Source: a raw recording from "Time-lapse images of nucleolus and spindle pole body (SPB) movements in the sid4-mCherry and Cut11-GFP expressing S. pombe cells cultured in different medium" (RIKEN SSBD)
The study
Live fission yeast (Schizosaccharomyces pombe) grown in five media (YEA with 3% glucose as reference, YEA with 0.04% glucose, YEA with 3% glucose plus NH4Cl, EMM and EMMG) were filmed to examine how nutrients affect movements in the nucleus. Each medium was imaged on a single day.

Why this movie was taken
It is one of several fields for YEA with 3% glucose plus NH4Cl (dose unknown), and was not chosen for any event. Grey is Cut11-GFP (488 nm), marking the nuclear envelope. The archive title also names the nucleolus and spindle pole body (Sid4-mCherry), but this recording has no red channel, so neither has its own marker. Single panel, 512 x 512 px, 0.16 µm per pixel; 61 frames, 30 s apart, 0 to 30 min after acquisition began. No stimulus during imaging is recorded; temperature and time in the medium are unknown. Each frame is a maximum projection of 41 spinning-disk planes 0.2 µm apart, lightly smoothed, so depth is lost and envelopes can look like mottled discs. Cell bodies show only as faint background. Contrast is fixed, with no bleaching or drift correction. Five wholly black frames are missing files, not events.

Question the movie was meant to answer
In this medium, how do the labelled nuclear envelopes behave over 30 min in position, shape, number and brightness, if they change at all?

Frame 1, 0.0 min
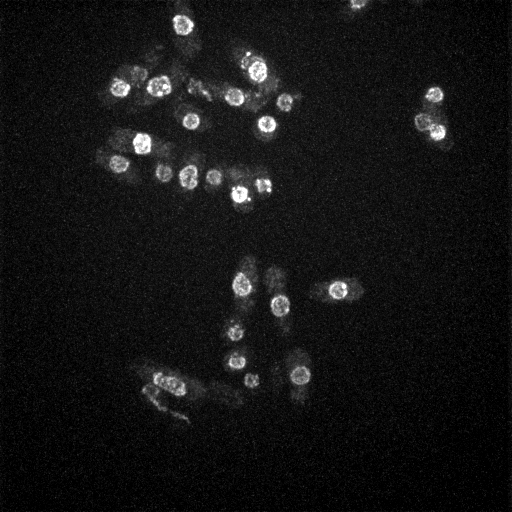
Fission yeast keeps its genome inside a nuclear envelope that stays largely closed even in mitosis. Cut11, a transmembrane nucleoporin related to Ndc1, sits in nuclear pore complexes and, as known from other work, also joins the spindle pole bodies as they insert into the envelope at mitosis. Cut11-GFP therefore outlines the nucleus. Interphase microtubules normally push it toward mid-cell, while the anaphase spindle stretches it into a dumbbell and then two daughters. The movie asks how nuclei move, deform or divide over 30 min in glucose-rich medium with added ammonium, though one field without the reference medium cannot isolate the ammonium effect.

Most cells now carry one compact, rounded nucleus about 2.5–3.5 µm across, consistent with interphase. Uneven, mottled rims probably reflect clustered pores, flattened by projection. Several nuclei carry intense spots on or just beside the envelope; these could be pore clusters or Cut11-rich membrane, and without Sid4 they cannot be called spindle poles. Some nuclei are lobed, and one, about 6 µm long, could be an early division or two overlapping nuclei. Beside it, a faint rounded body trails a thin Cut11-positive strand about 7 µm long, already weak near its middle. This looks most like a late-anaphase bridge, although no second daughter is visible and a membrane tether remains possible. Elsewhere a ragged patch lacks a closed outline: possibly the cap of a nucleus at the stack edge, cortical ER or a damaged cell. Brightness varies widely between cells, perhaps through differing Cut11 levels.

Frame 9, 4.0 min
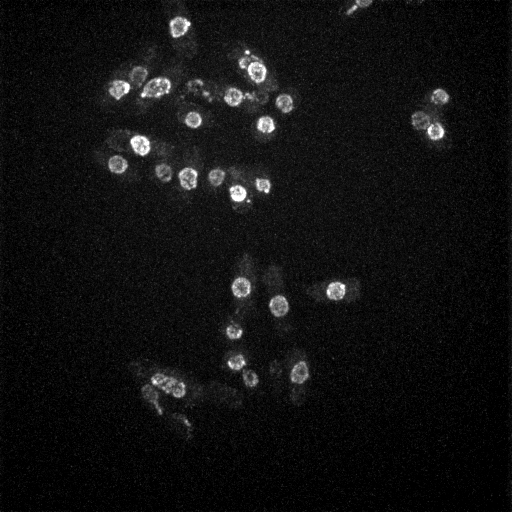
One cell is probably finishing nuclear division while another may be in anaphase. Beside the 6 µm nucleus, the faint body's Cut11-positive strand is continuous but thin until 2.5 min and loses its middle by 3 min; the two remnants then draw apart. This fits a late-anaphase bridge breaking at its midzone, where pore complexes are dismantled and the envelope opens locally in other work (PMC11148042). By 4 min the far remnant ends beside a very faint patch that could be the second daughter, but a retracting membrane tether is not excluded. The 6 µm nucleus itself keeps its length, which argues against anaphase there.

A nucleus cut by the field edge grows a bright, straight Cut11-positive rod, from about 1 µm at 0.5 min to about 2.5 µm at 4 min. Such steady growth suggests membrane drawn around an elongating spindle, although microtubules outside the nucleus could also pull out a projection.

The large nucleus with several bright spots lengthens steadily from about 4.3 to 5.6 µm and ends with a bright focus at a pointed tip; an early spindle or interphase microtubules could both do this. Elsewhere, one pear-shaped nucleus rounds up and another becomes oval. Microtubules pushing on the envelope deform it reversibly in other work (PMC6829894), so they are the probable cause, though unlabelled here.

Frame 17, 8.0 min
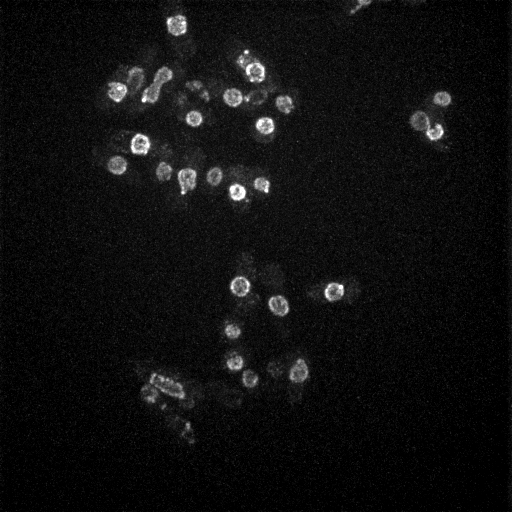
One nucleus now appears to be dividing. The large, many-spotted nucleus narrows and lengthens from about 6 min, swings its long axis, and by 7.5–8 min is a waisted dumbbell roughly 7 µm long, up from about 5.5 µm. This fits early anaphase B of closed mitosis: an unlabelled spindle probably pushes the poles apart inside a continuous envelope that must reshape around two chromosome masses. The bright spot at one tip may be Cut11 at a spindle pole.

The broken strand beside the 6 µm nucleus resolves as a finished division should. The near body absorbs its stump between about 4.5 and 8 min and keeps a bright focus where it entered; the far remnant condenses to another focus by 5.5–6 min, on the facing side of a faint, rounded outline about 8 µm away, probably the second daughter. Bridge membrane is probably drawn back into both envelopes.

The rod on the field-edge nucleus stays straight and reaches about 3 µm, still consistent with an anaphase bridge whose far end is hidden.

The 6 µm nucleus barely lengthens, but its inner partitions fade into one continuous outline, favouring a single stretched nucleus of unknown cause. Another nucleus extends a tapered, bright-tipped projection by 8 min, probably under local microtubule force. Most others stay rounded, consistent with interphase.

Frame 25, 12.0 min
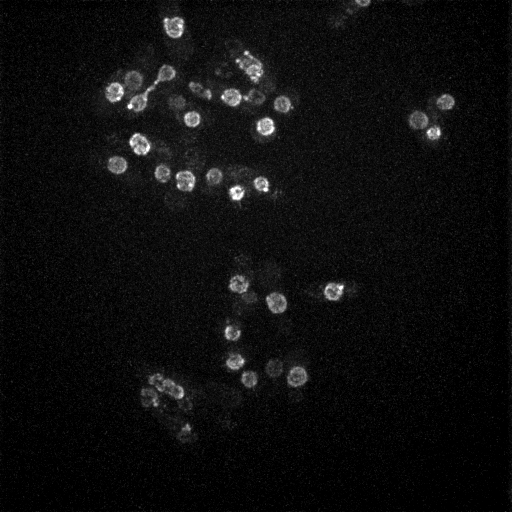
The dividing nucleus has moved well into anaphase B. Its waist thins to a narrow bridge by about 9–9.5 min, and its ends move from about 7 to 10 µm apart, roughly 0.7 µm/min and within the range of fission yeast spindle elongation in other work. Two similar-sized daughters round up while a continuous Cut11-positive strand still joins them, as expected if the unlabelled spindle is pushing inside the bridge. The bright spot stays at the outer tip of one daughter, where a spindle pole should lie; the other end shows no equally bright spot.

A second bridge probably breaks at the field edge. The rod on that nucleus thins and snaps by 9.5 min, leaving a short stub and a free bright fragment that fades by 12 min, while a faint patch emerges farther along the same line. Anaphase completing, with a sister rising into the imaged depth, explains this better than an interphase projection. The earlier pair also now shows two rounded bodies, each with a bright focus on the side facing the other.

Interphase nuclei recoil instead: the tapered projection persists to 11 min, then is gone by 12 min, and an egg-shaped nucleus becomes round. Release of microtubule force is a probable cause.

The stretched 6 µm nucleus becomes segmented by 12 min without lengthening, perhaps because only its cap is still imaged. A bright nucleus dims, uncovering a dimmer elongated one beneath it.

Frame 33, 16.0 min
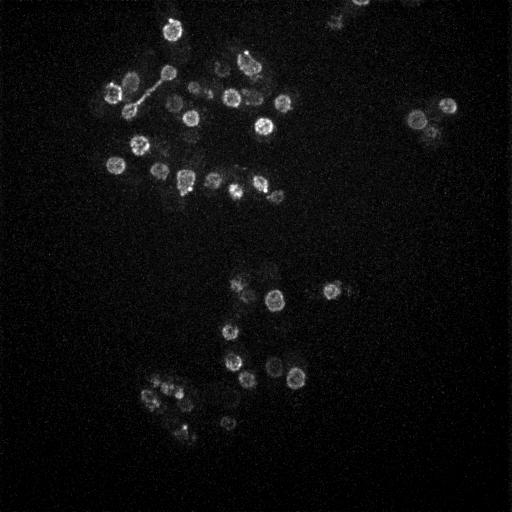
The dividing cell reaches the end of anaphase B, still with a continuous envelope. Its tip-to-tip length grows from about 10 µm at 12 min to 11.2 µm at 14 min, then holds near 11.3 µm to 16 min, so spindle elongation has probably stopped. The Cut11-positive bridge lengthens from about 3.4 to 5.9 µm. One daughter stays about 2.7–2.9 µm wide while the other narrows, so membrane transfer into the tube is possible but not shown. The bright spot at one outer tip persists to 13.5 min and is gone by 14.5 min. In other work Cut11 stays at spindle poles until about mid-anaphase (PMC5981266); its loss fits a pole leaving that state, though rotation or bleaching could contribute.

Beyond the field-edge nucleus, the faint patch becomes a rounded nucleus about 2.5 µm across with a bright focus on its bridge-facing side at 15 min, supporting a second daughter there.

One large nucleus draws out to a tapered, bright-spotted end, reaching about 4.3 µm. Microtubule force is likely, but the dividing nucleus also began this way.

The bright nucleus overlying the elongated, spotted one fades almost completely, leaving that dimmer nucleus and its detached focus in place: these were two overlapping nuclei, not one. The segmented 6 µm structure dims into pieces without lengthening, again unlike anaphase. Several other nuclei fade while faint ones appear elsewhere, probably by moving through the imaged depth.

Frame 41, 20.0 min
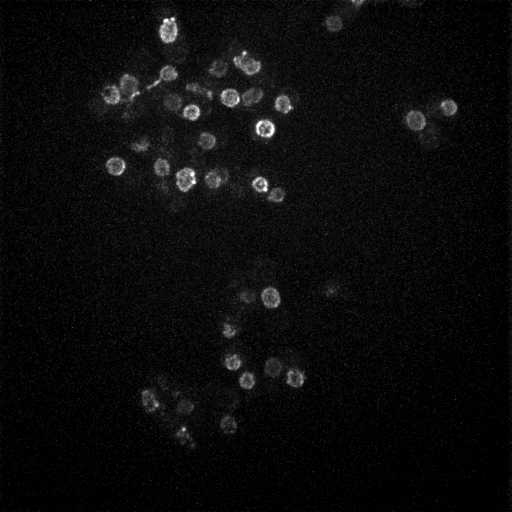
The dividing cell may now be breaking the membrane link between its daughters. The Cut11-positive bridge stays continuous until 19.5 min, then has a gap nearly 2 µm long close to its middle at 20 min. In other work, pore complexes disassemble at the anaphase bridge midzone, locally opening the envelope around the spindle (PMC11148042), so this is a plausible start of separation. The evidence is one frame, though: the daughter beyond the gap has been fading since about 17.5 min and is almost gone. It has probably left the imaged depth, which could also hide the bridge. Other nuclei fade while the probable sister of the field-edge nucleus completes its ring by about 18–20 min, as if parts of the sample shift in depth.

The tapered, bright-spotted nucleus retracts its point by 17.5 min, and its spots lie on another side by 20 min. Recoil and rotation favour transient force over mitosis. Another nucleus becomes oval, about 4 µm long, with two neighbouring spots at one end; without Sid4 these cannot be called separating spindle poles. A third becomes lobed at 20 min.

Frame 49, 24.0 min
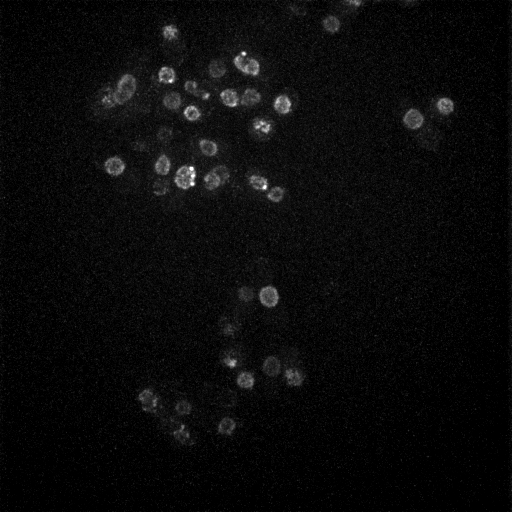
The dividing nucleus appears to have completed separation: the Cut11-positive link to its lost partner breaks down, and the visible daughter absorbs its stump. By 21.5 min only a stub about 1 µm long remains, tipped by a bright spot at 22 min. By 23.5 min it is gone and the daughter is round, about 2.7 µm across. Because this daughter stays sharp, its recoil makes real severing more likely than depth loss alone, resolving much of my doubt about the 20 min gap. Pore disassembly and resealing probably underlie it, but the sister's fate is hidden.

Interphase nuclei keep yielding to local force: one shifts about 1 µm, mostly by 21.5 min, then turns oval, while another becomes teardrop-shaped. The large spotted nucleus spreads its spots along one side without lengthening, so mitosis remains unproven.

Several nuclei turn from rings into ragged patches while faint rings emerge elsewhere. Movement through the stack edge, leaving only envelope caps, probably explains this better than envelope breakdown.

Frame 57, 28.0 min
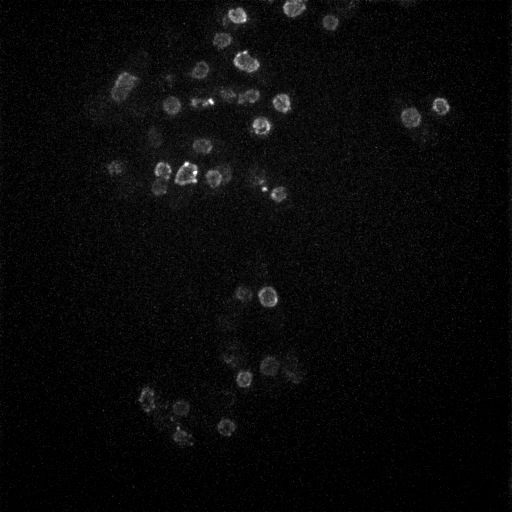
Nuclear envelopes in the crowded group change mainly because their cells move. Between 25.5 and 26 min two sharp nuclei fade abruptly, one of them the surviving daughter of the followed division, which dims to a ragged patch; at least two complete rings appear nearby, a small nucleus jumps or is replaced, and isolated nuclei elsewhere hold still. Such a sudden, local change suggests cells rolling or being pushed, possibly by growth or a neighbour separating, rather than nuclear motility or whole-field drift. The daughter's loss from view therefore says nothing about its integrity.

One ragged patch regains a round, closed rim by 28 min while another nucleus fades from ring to patch, supporting envelope caps over breakdown. A third loses most of its rim but keeps two spots, later one dominant; these resemble concentrated Cut11 foci, though their identity is unknown.

The large spotted nucleus becomes angular, with spots near its corners, without lengthening. The large oval nucleus also turns squared after briefly forming a point. Uneven microtubule forces or membrane tension may shape both; no new anaphase is visible.

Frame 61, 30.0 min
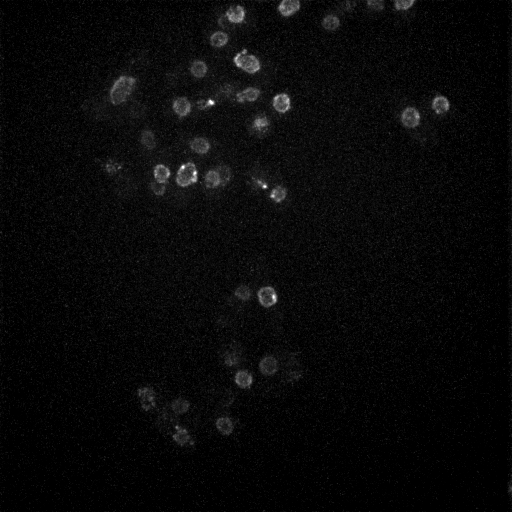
Nuclear envelopes end the recording still being reshaped locally, with no new anaphase. The large spotted nucleus loses its corners and becomes a smooth oval by 29.5–30 min, and the large squared nucleus also softens to an oval, so both probably relax as uneven force or tension eases. In the first, the two strongest Cut11 foci stay roughly 2 µm apart in projection. That favours no spindle elongation, but a metaphase spindle can hold a similar length in other work, so early mitosis remains possible without Sid4.

One nucleus in the crowded group shifts about 1 µm between 28.5 and 29 min while neighbours hold still, through either cell movement or nuclear motility. A neighbouring two-spot nucleus briefly shows part of a ring, then dims around one persistent focus. Another sharp ring becomes a patch from 29.5 min, again probably an envelope cap.

Both bodies of the earliest division are still visible, faint and rounded, about 8 µm apart. Over 30 min one nucleus was followed through anaphase, a second pair finished separating and a third probably did so at the field edge; this field cannot attribute any of these to ammonium.

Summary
Fission yeast keeps its nuclear envelope largely closed through mitosis, so one Cut11-positive membrane must resist local pushing in interphase and stretch around the spindle in division. Most nuclei here look like interphase: compact, rounded and near their starting place, with repeated, reversible deformation. One grew a bright-tipped projection by 8 min and lost it by 12 min, then tapered again near 16 min and retracted by 17.5 min. Microtubule forces and envelope tension are the probable causes, but neither is labelled.

Three nuclei divided or probably did. One was followed through anaphase: it narrowed from about 6 min, formed a 7 µm dumbbell by 8 min, reached 10 µm at 12 min and stopped near 11.3 µm from 14 min, its daughters joined by a thin tube. A gap appeared at 20 min, and by 23.5 min the visible daughter had absorbed its stump while its sister had faded from view. A second was already in late anaphase: its bridge broke by 3 min and its remnants condensed into foci on two faint daughters by 8 min. A third, at the field edge, probably did the same: a rod grew from 0.5 min, snapped by 9.5 min, and a sister nucleus emerged along the same line by about 18 min. Around 25.5–26 min crowded nuclei shifted abruptly, probably because whole cells moved.

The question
The movie answers this partly. Shape is the clearest: reversible interphase deformation (8–12 and 16–17.5 min) against progressive mitotic elongation (6–14 min). Most trackable nuclei keep roughly the same place, with slow drift or occasional shifts near 1 µm; the larger changes at 25.5–26 min probably reflect cells. In number, one division is followed to separation (20–23.5 min), one finishes early (0–8 min) and one is probable (0.5–18 min). Other appearances and losses are probably depth changes. Many nuclei dim between 0 and 30 min, but bleaching and focus prevent reading this as less Cut11. With one field and no reference medium, the movie cannot say whether ammonium altered any of this.

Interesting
1. Cut11 foci persist for long periods, and some appear where a broken bridge has been drawn back. In the earliest division each daughter keeps a focus on its bridge-facing side for at least 15 min. Two other nuclei keep a focus from 0 to 30 min, one after its rim has largely disappeared. Absorbed bridge membrane rich in pores could explain the first group; pore clusters or Cut11 at spindle poles could explain the others. I am confident of persistence, not identity. Imaging Sid4-mCherry and a second nucleoporin would distinguish them.

2. The followed nucleus shows a strong focus at only one outer tip, present until 13.5 min, when it is over 10 µm long. Cut11 might load or leave the two poles unequally, but projection, rotation or bleaching could produce this. My confidence is low. Measuring Cut11 at both Sid4-marked poles in 3D, across many mitoses, would test it.

3. Bridges break near their middle and their remnants are absorbed by the daughters. Stump absorption is convincing in two cells; return of that membrane to the daughter's surface is tentative, because the narrowing of one daughter at 12–16 min overlaps its loss from the imaged depth. Surface-area measurements in 3D, with a membrane marker and a nuclear-import reporter for sealing, would test it.

